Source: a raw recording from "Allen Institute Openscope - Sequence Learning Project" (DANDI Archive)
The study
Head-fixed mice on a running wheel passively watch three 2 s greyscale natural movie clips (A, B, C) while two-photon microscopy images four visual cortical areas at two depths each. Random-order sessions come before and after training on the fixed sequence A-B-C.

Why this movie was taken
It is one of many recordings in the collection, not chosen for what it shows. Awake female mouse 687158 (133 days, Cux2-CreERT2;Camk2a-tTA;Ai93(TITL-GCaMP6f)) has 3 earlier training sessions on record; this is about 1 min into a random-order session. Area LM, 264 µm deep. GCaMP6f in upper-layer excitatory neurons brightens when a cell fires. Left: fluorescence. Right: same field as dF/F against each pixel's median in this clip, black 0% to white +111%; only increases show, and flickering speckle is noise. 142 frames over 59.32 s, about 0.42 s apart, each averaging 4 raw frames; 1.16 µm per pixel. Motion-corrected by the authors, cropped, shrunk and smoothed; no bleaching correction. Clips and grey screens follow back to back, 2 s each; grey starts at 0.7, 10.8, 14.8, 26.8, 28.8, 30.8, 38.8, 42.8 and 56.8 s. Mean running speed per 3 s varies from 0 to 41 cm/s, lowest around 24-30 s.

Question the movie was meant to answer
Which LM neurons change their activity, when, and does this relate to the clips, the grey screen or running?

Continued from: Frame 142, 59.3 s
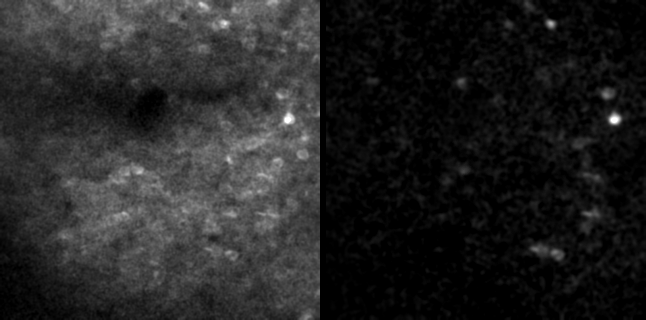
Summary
LM's upper-layer excitatory neurons combine visual input with recurrent and state-related input, and GCaMP6f reports the calcium that enters when they spike; single spikes mostly escape detection at this scale [PMC8060029]. Small groups fired in turn, typically for about a second or less, while most cells stayed near their medians. Groups changed across stimulus switches, but also within clips (3.8, 8.4 s) and within grey (11.4–12.6 s). Activity thinned around 10.1, 14.3, 34.5 and 51.3 s, all but the last two stretches of it in fairly steady running, and was strong at 7.6, 26.5, 44.6 and 53.9 s. From 22.7 to 25.2 s one neuron stayed saturated, probably through sustained spiking. During the long grey run from 26.8 s LM kept a slowly changing ensemble with the mouse almost still, and new bursts came at 30.7 s, about when running resumed. A below-vessel cell burst from 46.3 to 47.5 s, paused, and burst again at 48.8 s. The last grey group dimmed as a clip-period cell returned at 59.3 s.

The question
Partly. About five cells were active at a time in both clips and grey, and population activity did not follow the 3 s running speed beyond chance; in other work the sign of running's effect varies among higher visual areas [PMC8967903]. The diffuse signal fell by about 2% in the first second of grey, a small visual effect. A right-side cell fired in clips A, B and C (0.0, 35.8, 47.5, 53.9, 56.0–56.4, 59.3 s) and stayed low in all nine grey periods, and a top-edge cell burst only in clips (7.6, 19.8, 46.3, 53.9 s), so both may prefer clips. Upper-right, lower-edge and vessel-side cells were on average stronger in grey, though the upper-right one stayed bright into a clip around 33.7 s. These preferences are tentative among some 130 cells. Responses to repeats of one clip were only slightly more alike than responses to different clips, and three successive showings of B from 48.8 s recruited largely different cells. The lower-right cell fired in both conditions (0.0, 27.3 s). Strong bursts at 26.5–27.3 s show that running is not required.

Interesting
1. Strongly bursting neurons lit their proximal dendrites (17.7, 22.7, 26.5, 30.7, 35.8, 44.6, 54.3 s), and in several the dendritic signal was lost before the somatic one. Backpropagating spikes probably explain the lighting, with local dendritic spikes an alternative. I am confident of the lighting, less so of the order: most of these somata were off scale, and of two that were not, the dendrites fell faster than the soma after 44.6 s but about equally after 17.7 s. Faster imaging of single dendrites with simultaneous somatic recording would test it.

2. Upper-right, lower-edge and below-vessel somata were active together in three grey stretches (from 0.7, 26.8 and 42.8 s), but not in those from 10.8, 14.8 or 38.8 s. They could share recurrent input or a behavioural state. Confidence is low, with few coincidences among many cells. Correlations across the whole session against shuffled data would test it, as would holographic stimulation of one member.

3. Lower-left neuropil brightened more than the rest of the field at 7.6, 12.6 and 21.5 s (by about 15% at 21.5 s), in clips and grey, whereas the rise at 3.4 s was field-wide. Shared axonal input or arousal could cause this; depth shifts could contribute. Confidence is moderate to low. Axonal calcium imaging with pupil tracking and a static reference fluorophore would separate these.

